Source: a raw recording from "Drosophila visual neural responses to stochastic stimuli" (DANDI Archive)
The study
The authors alter ion channel expression in single neuron types of the Drosophila motion-detection circuit and ask how the timing of excitatory and inhibitory inputs relates to the speed tuning of the direction-selective cells T4 and T5. CT1 is an inhibitory amacrine cell in this circuit.

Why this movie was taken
It is one of many recordings collected to measure how individual cell types respond to visual stimuli. This is a female control fly with no manipulation listed (CT1_GC6f); other flies in the set carry RNAi against the calcium channel cacophony in CT1. The living optic lobe is imaged by two-photon microscopy (930 nm); CT1 expresses GCaMP6f (brighter when calcium rises). There is one fluorescence panel; which CT1 region is in view is not stated. The clip runs 0-59.69 s, 195 frames about 0.31 s apart, each averaging 4 raw frames (assuming 13 Hz; the series header says 3 Hz, taken as an error), so faster changes are blurred. It is an excerpt from mid-session; stimulus content and times are not stored. Stripes or uniform flicker are probably stray stimulus light. Stored frames appear motion-corrected: black margins and jumps may remain, and 5 raw frames were moved back. No bleaching correction; 1 px smoothing, fixed contrast, scale unknown. The clip was not chosen for its content and may be uneventful.

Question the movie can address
Does CT1 fluorescence change during the clip and, if so, where, when, and locally or across the whole labelled structure?

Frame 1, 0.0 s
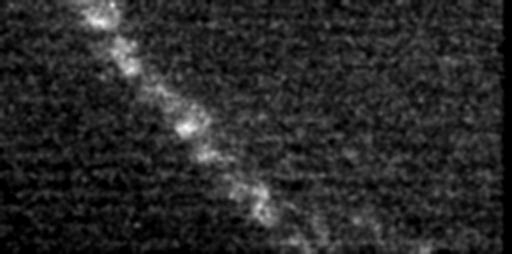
CT1 is an inhibitory amacrine neuron, one per optic lobe, whose single arbor contributes a terminal to nearly every visual column, in medulla layer 10 and again in lobula layer 1. From other work, these GABA-releasing terminals contact T4 dendrites in the medulla, where they respond to brightening, and T5 dendrites in the lobula, where they respond to darkening. Terminals of this one cell can act almost independently because the thin neurites joining them isolate them electrically. Their inhibition, delayed relative to excitation, helps suppress motion in the non-preferred direction. The study asks how channels such as cacophony set that timing; this fly is an unmanipulated control, so its terminals provide the reference.

Here CT1 forms a narrow beaded band, with bright clumps separated by dimmer stretches, as expected of neighbouring terminals in one layer cut edge-on. The clumps are probably single or a few column terminals, but the frame cannot tell medulla from lobula. GCaMP6f is brightest in a clump midway along the band and at one end, which could mean higher calcium there, more indicator, or better focus. The neuropil alongside is near background. One frame gives no response, only a starting level for judging local or shared changes.

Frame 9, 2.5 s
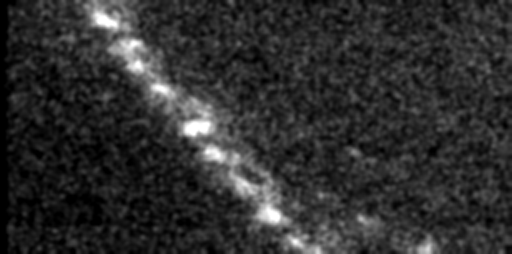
CT1 terminals along the whole visible band brighten together, most simply a calcium rise shared across many columns, and they do so soon after the light reaching the detector changes. Until about 0.6 s the background carries steady stripes; from 0.9 s the stripes are gone and the background instead flickers from moment to moment, so the visual stimulus has probably changed. GCaMP6f is lowest at 0.9-1.2 s, climbs through 1.5-2.2 s and reaches almost twice that level by 2.5 s. Terminals at the end away from the side process are already high by 2.2 s, while the mid-band clump and its neighbours make their largest step at 2.5 s; this does not amount to visible spread. The surrounding neuropil does not rise to match, so stray light itself is an unlikely cause.

Because CT1 terminals are electrically isolated, a near-simultaneous rise probably means that each column received its own excitation, as a flickering wide field would provide. From other work, those inputs include Mi1 in the medulla, or Tm1 and chiefly Tm9 in the lobula (PMC8371135). Calcium entering the terminals would promote GABA release onto T4 or T5 dendrites. A delay of 0.6-1.6 s is long for a simple response to a light step, so ongoing flicker is a likelier drive than its onset. The brain also shifted at 1.5 and 2.5 s, so a better focal plane may add to the rise.

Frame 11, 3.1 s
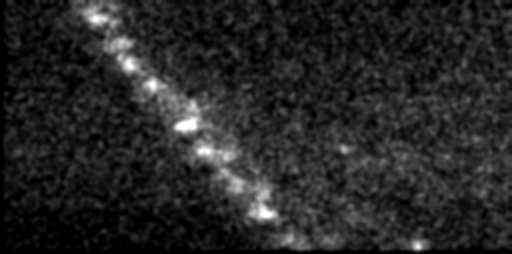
CT1's shared calcium signal slips from its peak but stays well above its starting level. GCaMP6f is almost unchanged at 2.8 s. By 3.1 s it is lower in several terminals, most clearly toward the two ends of the band, so the band as a whole loses about 15%, while the mid-band clump holds and remains brightest. The order is too ragged to show calcium spreading along the neurite.

A partial fall in one 0.3 s step could be the start of a transient's decay, as pumps and buffers clear calcium when excitatory drive weakens. GCaMP6f itself takes a few tenths of a second to dim, so calcium, and with it GABA release, may have dropped sooner than the fluorescence. Most of the rise remains, which fits continued input or this lag.

The band shifts between 2.8 and 3.1 s, and some clumps change shape, so a changed focal plane could account for the fall. One step therefore cannot show that calcium has begun to clear.

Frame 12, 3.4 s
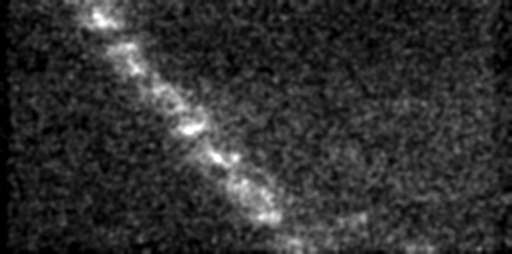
CT1's terminals stay at a raised calcium level here, while the brain moves enough to bring a slightly different slice of the arbor into focus. GCaMP6f summed along the band is back near its 2.5 s peak, so the dip at 3.1 s was not the start of a decay. It is only less concentrated in compact clumps: the mid-band clump and some others lose peak brightness, yet the dimmer stretches between them fill in, and terminals at the end away from the side process and one just beyond the clump gain. Terminals also change outline, some now resembling open loops, and an isolated spot away from the band disappears. A calcium change can brighten or dim a terminal, but it would not rearrange its shape within 0.3 s.

The loops may be fine CT1 branches wrapping unlabelled neurites, such as the T4 or T5 dendrites they inhibit, though noise could produce similar shapes. Brightness moves within the band rather than falling, so there is no evidence of calcium clearance, and movement is the likelier cause of the earlier dip.

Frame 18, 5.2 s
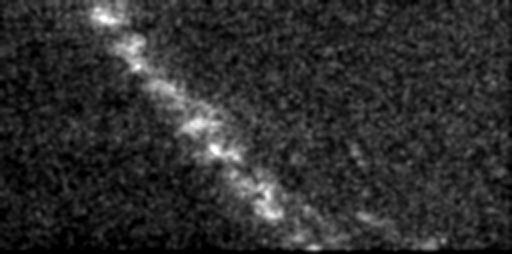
CT1's terminals hold their raised calcium level for another 1.8 s while the background keeps flickering. GCaMP6f summed along the band stays about 55% above its level in the first second of the clip, with no trend. The mid-band and neighbouring terminals look dimmer and smeared at 3.7 and 4.3 s, then sharper and brighter at 4.0 and 4.6 s. Since dimming comes with blurring, brain movement during frame averaging explains much of this alternation, although brief shared fluctuations in visual input could add to it.

A plateau this long makes GCaMP6f lag alone a poor explanation for the signal that remained at 3.1 s. Continuing excitation by a flickering stimulus could hold calcium up, and with it graded GABA release, but a lasting change of focal plane would look similar.

The terminals keep their order and spacing, supporting their reading as fixed columnar units. The open loop at 3.4 s gives way to compact clumps, so it was probably noise or focus rather than branches wrapping dendrites. Beside one end, a faint process becomes more continuous by 5.2 s, probably a CT1 neurite entering focus.

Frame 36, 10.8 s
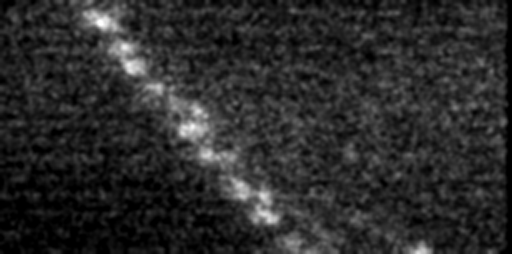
CT1's terminals lose part of their raised calcium signal together at the start of this interval and then hold a lower level. GCaMP6f summed along the band falls by about a quarter between 5.5 and 6.5 s, then stays nearly flat to 10.8 s, still above its level at 0.9-1.2 s. No wave travels along the band. The mid-band clump remains bright throughout.

The fall coincides with a change in the light: at 5.8 s the background stops flickering and the stripes seen at the start of the clip return, lasting to 10.8 s. If flicker was driving the columns, its end would let calcium entry slow and pumps clear the ion within about a second, as happens here, and GABA release onto T4 or T5 dendrites would ease with it. The raised signal lasted about as long as the flicker, which strengthens its reading as a response and fits focus less easily. The remaining level could be resting calcium, steady input or a changed focal plane.

A spot at the far end of the side process brightens from 8.0 s, but it lies at the image edge, where movement could bring more of the neurite into view.

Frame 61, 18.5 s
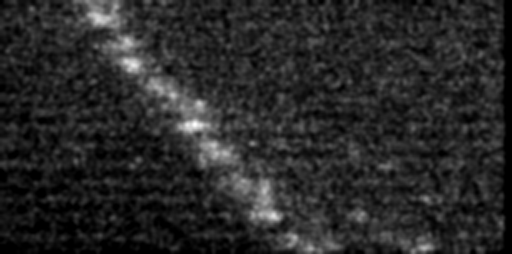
CT1's terminals show at most a weak, brief calcium rise here, followed by a slow sag. The stripes give way to a flickering background at 11.1 s, and GCaMP6f along the band is about 15% higher at 11.4 s, in the mid-band clump and several terminals on both sides, but it is gone by 12.3 s. The flicker then continues to about 15.7 s without the sustained rise seen in the first seconds of the clip. CT1's drive from the same kind of light therefore seems to vary, through adaptation, stimulus content or the fly's state, or the earlier rise owed something to focus.

The band loses a further tenth or so by 15.4-15.7 s, just before the stripes return at 16.0 s, so this slow fall is not a response to their return. It is weakest near 16.6 and 17.2 s, when terminals are smeared, and the mid-band clump is compact and bright again by 18.5 s; movement probably contributes to that dip.

The spot at the end of the side process persists, so it is probably a stable part of CT1's arbor rather than a local calcium transient.

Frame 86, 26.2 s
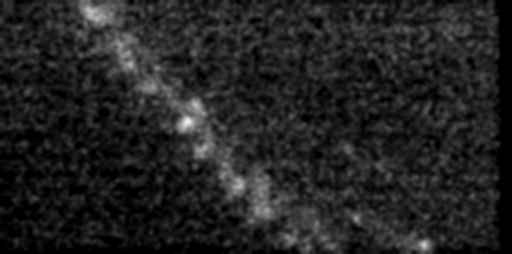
CT1's terminals show no shared calcium rise over these 7.7 s, although the light changes midway. Stripes persist to 20.9 s, the background flickers without them from 21.2 to 25.8 s, and faint stripes are back at 26.2 s. GCaMP6f along the band is only slightly higher at 21.8-22.2 s, mainly in the terminal at the end away from the side process, and from 22.5 s it stays among the lowest levels so far. Flicker therefore does not reliably raise calcium in these terminals. Their columns may be adapted or poorly driven by this part of the stimulus. The signal that remains fits resting calcium or steady input better than a stimulus response.

At 26.2 s, GCaMP6f is weaker in the terminals toward the end away from the side process, while the mid-band clump stays bright. A local loss of excitation could do this, since CT1 terminals can act separately, but the band also looks thinner and one moment cannot establish a decline.

The mid-band clump repeatedly resolves into a brighter part and a smaller partner, so it probably contains two neighbouring terminals or two lobes of one. The spot on the side process persists too, supporting its reading as a fixed part of the arbor.

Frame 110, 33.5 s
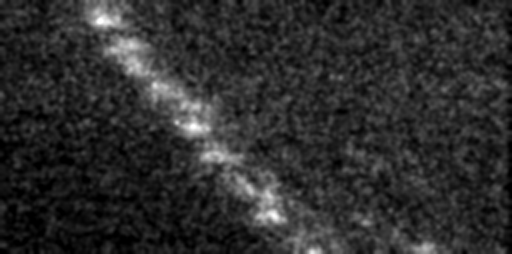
CT1's terminals brighten along the whole band at the end of this interval, a shared rise of more than half that again suggests calcium entering many columns together. GCaMP6f is low at 32.6 s, climbs through 32.9 and 33.2 s and is high by 33.5 s, with terminals on both sides of the mid-band clump rising over the same steps and no visible spread between them. The band brightens between the clumps too, and it shifts very little during the climb, so sideways movement is an unlikely cause; a change of depth could still contribute.

The light again changes beforehand. Stripes fill the background from 26.2 to 31.1 s, and from 31.4 s it flickers without them. The rise follows the start of flicker by about 1.5-2 s, a delay similar to that at the start of the clip, which fits drive by something within the flickering stimulus rather than by its onset.

A smaller shared rise, about a quarter, appears at 26.8-27.4 s, soon after stripes returned, and fades by 28.0 s. The terminals that were weak at 26.2 s recover with it, so theirs was not a lasting local loss of excitation. Because this rise falls outside the flicker, not every shared change follows that light.

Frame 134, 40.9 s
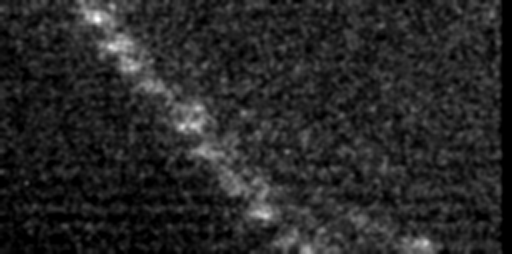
CT1's terminals hold a shared rise for several seconds and then return together to a low level, most simply calcium clearing as excitation of their columns ends. GCaMP6f peaks at 33.8 s and stays about 50% above its level before the rise through 36.3 s. It then falls to near the earlier level by 38.2 s and shows only small fluctuations to 40.9 s, when the mid-band clump and the terminals between it and the side process are clearly dim.

The fall follows a change in the light: flicker continues to 36.0 s, and stripes are back at 36.3 s and remain to 40.9 s. The raised state therefore lasts while the background flickers and ends within about two seconds of its stopping, as at 5.8-6.5 s. That is slower than GCaMP6f's own decay, so input may wane gradually or residual calcium may clear slowly. If so, CT1's GABA release onto T4 or T5 dendrites would be strongest during flicker.

The brain jitters back and forth, most during the raised phase, without a steady drift. The spot on the side process brightens as the band dims, so a changing slice through the arbor may contribute.

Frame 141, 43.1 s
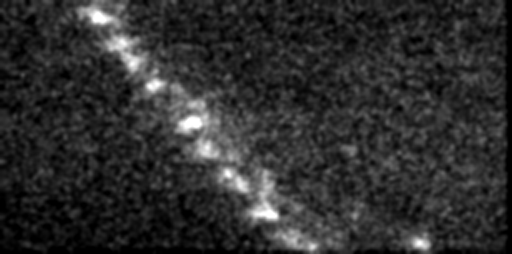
CT1's terminals brighten together at the end of this interval, probably another calcium rise across many columns. GCaMP6f is uneven and at its lowest at 42.2 s, partly recovers at 42.5-42.8 s, and by 43.1 s is about 30% higher than one step before, with terminals on both sides of the mid-band clump bright. The clump's small lead at 42.8 s is a single time step, too little to show spread along the neurite; separate columns excited at nearly the same time would fit better.

The stripes end after 41.2 s and the background flickers from 41.5 s, so the rise follows the start of flicker by about 1.5 s. Similar delays preceded the rises at 2.5 and 33.5 s. This favours a response driven by the flickering stimulus, though the delay is long for a simple light step.

Recovery within about a second means the dimming by 40.9 s was not permanent bleaching. The terminals look sharper as they brighten, but the band's width across the layer hardly changes, its total signal rises, and the brain moves only slightly at this step. In-plane blur therefore does not explain the rise, although a change of depth is not excluded. The spot on the side process shows no matching step, as expected if calcium enters mainly at the terminals.

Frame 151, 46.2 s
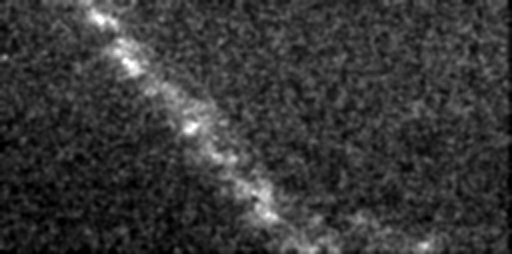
CT1's terminals keep most of the shared rise for nearly three seconds, as continued excitation of their columns would produce, and lose part of it only at the end. GCaMP6f peaks at 44.3 s, sags at about 45 s, and is high again at 45.8 s before falling at 46.2 s. The rise at 43.1 s was therefore not a single-moment fluctuation, and it outlasts the indicator's own decay, so real calcium would need continued entry. The background flickers throughout, consistent with a stimulus that keeps driving the columns.

The loss at 46.2 s is uneven. The mid-band clump shrinks, terminals on both sides of it weaken, and one farther toward the end away from the side process stays fairly bright. Separate columns losing drive at different times could do this. However, the gaps between terminals also fill with diffuse signal as the peaks fall, and the whole background is at its brightest then, so stray light and a small change of focal plane probably shape this last step.

The mid-band clump again splits into two parts at 43.7 and 44.6 s, supporting two adjacent terminals or lobes.

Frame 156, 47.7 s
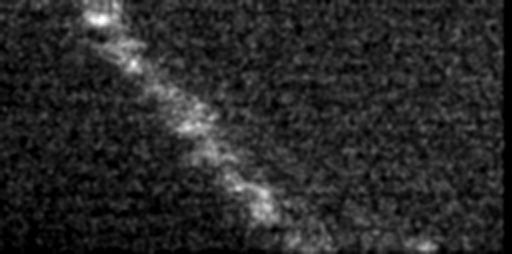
CT1's terminals settle at an intermediate calcium level, well below the preceding rise, just after the flicker stops. The stripes return at 46.5 s and persist to 47.7 s. GCaMP6f along the band drops to about three quarters of its earlier raised level by that first striped moment and then changes little. The end of the rise therefore falls close to the end of flicker, as it did at 5.8-6.5 and 36-38 s, which fits excitation of the columns ending with that stimulus. What remains is consistent with resting calcium or steady input.

At 47.7 s the mid-band clump loses its peak and spreads, while other terminals turn ragged; this is probably motion blur during averaging rather than weaker excitation, since the band's total signal hardly changes.

The whole background is brighter at 46.2 s and falls by 46.5 s, probably stray light, so part of the diffuse signal reported at 46.2 s was not CT1. Diffuse signal nonetheless remains between the terminals afterwards, so a changed focal plane may also contribute. The side-process spot almost vanishes at 46.5 s and returns by 47.1 s, probably because movement carries it across the image edge.

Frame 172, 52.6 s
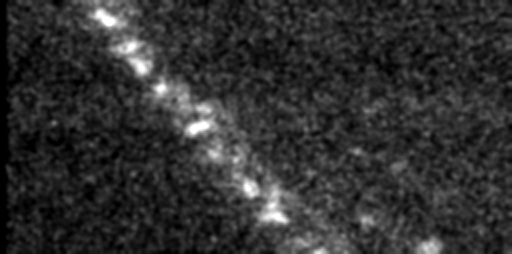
CT1's terminals brighten along the whole visible band by 52.3-52.6 s, probably another calcium rise shared by many columns, and again just after the light changes. Stripes fill the background until 51.1 s and it flickers from 51.4 s. GCaMP6f along the band is steady before that, dips slightly at 51.7 s, then climbs by about half by 52.6 s. Terminals at the end away from the side process and the mid-band clump step up first, at 52.3 s; terminals nearer the side process follow at 52.6 s. One time step is too little to show spread along the neurite.

Most of the rise is present at 52.3 s, before the brain shifts sideways at 52.6 s, so that shift did not cause it. The terminals do sharpen, and the side-process spot and faint spots near it are clearer at 52.6 s, so a change of plane probably adds to the last step. The rise follows the start of flicker by about 1 s, somewhat sooner than the one at 43.1 s.

The diffuse appearance at 47.7 s persists for over 2 s, so it was probably sustained defocus rather than only motion blur. The mid-band clump again resolves into two parts, strengthening the case for adjacent terminals or lobes.

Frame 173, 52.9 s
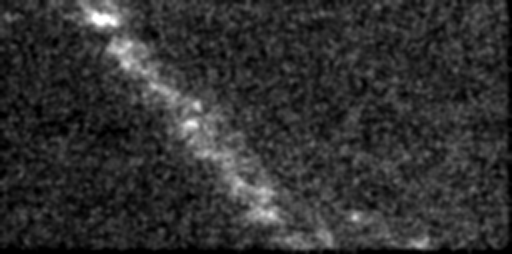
CT1's terminals lose their sharp peaks within a single step, but the band as a whole keeps much of the rise. GCaMP6f drops by about a quarter in the mid-band clump and similarly in several terminals on both sides, while the gaps between them fill with diffuse signal, the total along the band falls by only about a tenth, and the brain jumps sideways. Pumps and buffers could lower calcium in 0.3 s, but GCaMP6f itself takes a few tenths of a second to dim, and clearance would not fill the gaps. Blur from motion during averaging, or a new slice through the arbor, would do both.

The terminal at the end away from the side process stays bright. It could still be receiving excitation, since CT1 terminals act separately, but uneven refocusing across a tilted layer would also spare it.

Because the total remains well above its level at 50-51 s, the shared rise by 52.6 s is not explained by sharper focus alone, even though focus shaped how compact the terminals looked.

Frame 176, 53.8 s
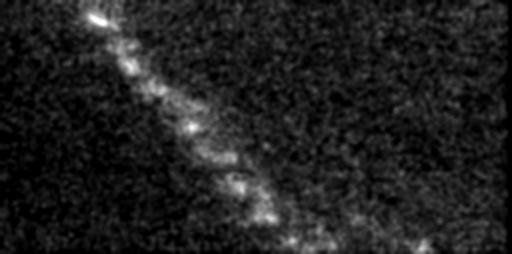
CT1's terminals show a weakening, fluctuating signal over this 0.9 s and no lasting calcium change of their own. GCaMP6f is concentrated in compact terminals along the band at 53.2 s, diffuse and back near the level before the rise at 53.5 s, then partly recovered and compact at 53.8 s, though the mid-band clump stays below its 53.2 s peak. Full calcium cycles this fast would be heavily smoothed by the indicator, and terminals blur as they dim. The brain is hardly displaced sideways, so if focus explains the alternation it must come from movement within a frame or in depth. The terminal at the end away from the side process changes less than the mid-band clump, so the alternation is not equal in all columns.

The background is brightest at 53.5 s and darkest at 53.8 s, as it flickers, probably with the stimulus. The terminals are sharp both at 53.2 s, with a bright background, and at 53.8 s, with a dark one, so their state does not simply follow the light. This gives no sign of whether they respond to brightening, as in the medulla, or to darkening, as in the lobula.

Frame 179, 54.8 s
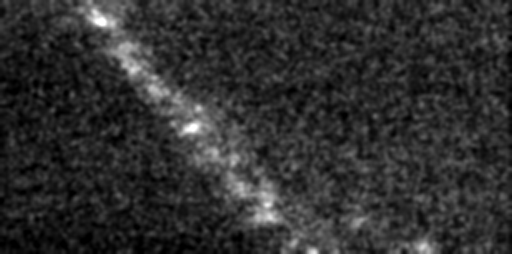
CT1's terminals change unevenly here: the mid-band clump regains brightness while its neighbours toward the end away from the side process rise briefly and then fade, with no calcium change shared along the whole band. At 54.2 s GCaMP6f is higher in the clump and in those neighbours; by 54.5 s the neighbours have dimmed while the clump keeps a compact bright core, and by 54.8 s they are weaker and more diffuse. Separate excitation of one group of columns could do this, because CT1 terminals can act independently. However, the clump also changes from broad to narrow and elongated within 0.3 s, which calcium would not cause, so a change in the depth of the slice is at least as likely; the band hardly moves sideways.

The background is brighter at 54.5 and 54.8 s than at 54.2 s, as the flicker continues, yet the clump's core remains compact and bright. The terminals' sharpness again does not simply follow the light.

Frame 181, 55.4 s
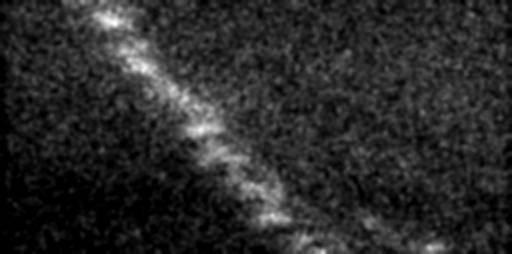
CT1's terminals between the mid-band clump and the end away from the side process regain signal over 0.6 s, so their fading by 54.8 s was not a lasting loss of excitation. GCaMP6f gathers into arcs there at 55.1 s and forms a nearly continuous bright band by 55.4 s. Meanwhile the mid-band clump loses its sharp peak and widens sideways. This could be a modest calcium rise in several columns as the clump's own drive eases, and it weakens the idea that the clump was excited alone.

Movement remains the simpler explanation. The band shifts sideways, and the clump and a terminal nearer the side process stretch in that same direction, as motion during averaging would produce. The side process also becomes more continuous by 55.4 s, suggesting a slightly different slice through the arbor. The background falls, most clearly on one side of the band, while these terminals brighten, so stray light does not explain their gain.

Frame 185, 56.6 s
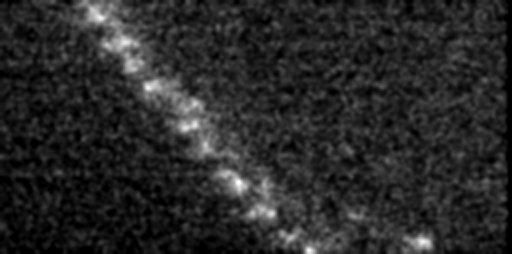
CT1's terminals return to separate units over this 1.2 s, and the modest extra signal fades as the flicker ends. The band's total is still raised at 55.7 s, although the brain has moved back and the mid-band clump has lost its sideways stretch, so the gain at 55.4 s was not only motion blur and may have been a small calcium rise. GCaMP6f then falls by about a fifth by 56.3 s, when stripes replace the flickering background, and partly recovers at 56.6 s. Excitation of the columns could be easing with the stimulus, as it seemed to at 36-38 and 46.5 s, but the change here is small.

The terminals resolve at 56.0 s, soften at 56.3 s and resolve again by 56.6 s. GCaMP6f could not follow full calcium cycles this quickly, so repeated motion or refocusing accounts for that alternation.

One terminal between the clump and the side process is clearly brighter at 56.6 s than at 56.3 s. Separate excitation of that column is possible, but it gains a sharper, arched outline as its surroundings darken, and it rests on one moment. The side-process spot also enlarges as the brain shifts it farther inside the image, which suggests better sampling rather than calcium entry.

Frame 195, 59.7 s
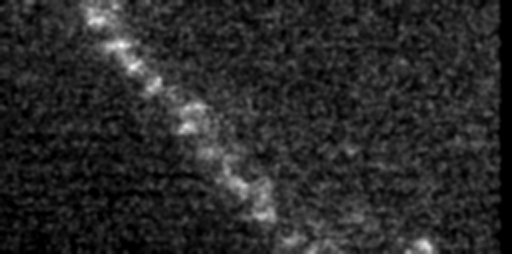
CT1's terminals drift down to a low signal by the end of the clip, with no new shared rise. GCaMP6f along the band falls by roughly a fifth from 56.6 s to 58-59 s and stays there apart from small fluctuations, while stripes fill the background. This fits the columns receiving little extra drive once flicker has stopped. The terminal between the mid-band clump and the side process that stood out at 56.6 s is weaker by 57.2 s, so separate excitation of that column was at most brief. The mid-band clump stays visible as two parts at several moments, strengthening the case for neighbouring terminals or lobes. By 59.7 s terminals toward the end away from the side process look more compact, but nearer ones remain diffuse, so uneven focus is a likely cause.

Across the clip, the light alternates about every 5 s between stripes and flicker. CT1's clearest rises, from 2.5, 33.5 and 43.1 s, all come during flicker, as does the smaller one at 52.3-52.6 s, and each recedes by or soon after its end. Flicker from 11.1 and 21.2 s brought no sustained rise, and movement in depth is not excluded, so a stimulus response is probable rather than proven.

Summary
CT1 is one inhibitory amacrine cell with terminals in almost every visual column. From other work, local excitation raises calcium in each terminal, and the GABA it releases onto T4 or T5 dendrites helps suppress non-preferred motion. Thin connecting neurites let the terminals act almost independently; in the lobula they respond to dark bars only about 5° wide (PMC8371135). Here CT1 forms a beaded row of probable column terminals whose order and spacing persist from 0.0 to 59.7 s.

The light reaching the detector alternates about every 5 s between steady stripes and a stripe-free, flickering background, with flicker starting at about 0.9, 11.1, 21.2, 31.4, 41.5 and 51.4 s. Terminals along the band brighten together during four of these six periods: strongly at 2.5-5.5 s, 33.5-36.3 s and 43.1-45.8 s, and more weakly from 52.3 s. The three strong rises average 35-50% above the preceding striped period. They begin about 1-2 s after flicker starts and recede as stripes return, within about two seconds. Flicker from 11.1 s brings only a brief small rise and that from 21.2 s almost none. No signal travels visibly between terminals.

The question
Yes, CT1 fluorescence changes, and the main changes are shared along the visible band rather than local. They are probably calcium responses to a stimulus shown during flicker. The rises change the band's total signal with little change in its width, and the difference from striped periods remains when only moments with little sideways movement are compared. Another control fly (rec_15982474), imaged at the same point in its session, shows the same alternation and a matching background flicker, so the flicker follows the stimulus; its CT1 signal is also higher on average during flicker. Two cautions remain. With six periods per fly, the timing match alone could still be chance, and the brain moves more during flicker, so movement in depth may contribute. A shared rise of about a quarter at 26.8-27.4 s also falls just outside flicker. Local differences, such as the terminal that stands out at 56.6 s, are brief and open to refocusing. Only part of CT1 is in view, so "shared" cannot mean the whole cell. Stimulus content is not stored, and the signal does not follow the background light moment by moment, so responses cannot be assigned to brightening or darkening.

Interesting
The rises lag the start of flicker by about 1-2 s and are missing in two periods. A feature within a stochastic stimulus, adaptation or the fly's state could each explain this. Confidence that flicker drives CT1 is moderate. Averaging over the full session with stimulus times, and a calcium-insensitive red protein to correct for focus, would test it.

The mid-band clump repeatedly resolves into two parts (26.2, 43.7, 52.6 and 59.7 s). These could be adjacent column terminals or two lobes of one. I am fairly sure of the split, but not of its meaning. A z-stack with a column marker, or small stimuli moved across neighbouring columns, would distinguish them.

GCaMP6f stays clearly above the surrounding neuropil between rises. Tonic calcium could support continuous GABA release, but abundant indicator at resting calcium would look the same. Confidence in tonic calcium is low. Comparing darkness, steady light and cacophony RNAi, with the red reference, would test the source.

The spot on the side process does not rise clearly with the terminals at 43.1 s and brightens as they dim by 40.9 s. CT1 may handle calcium differently there, or the spot may lie at another depth near the image edge. Confidence is low. Fast volumetric imaging centred on that process would test this.

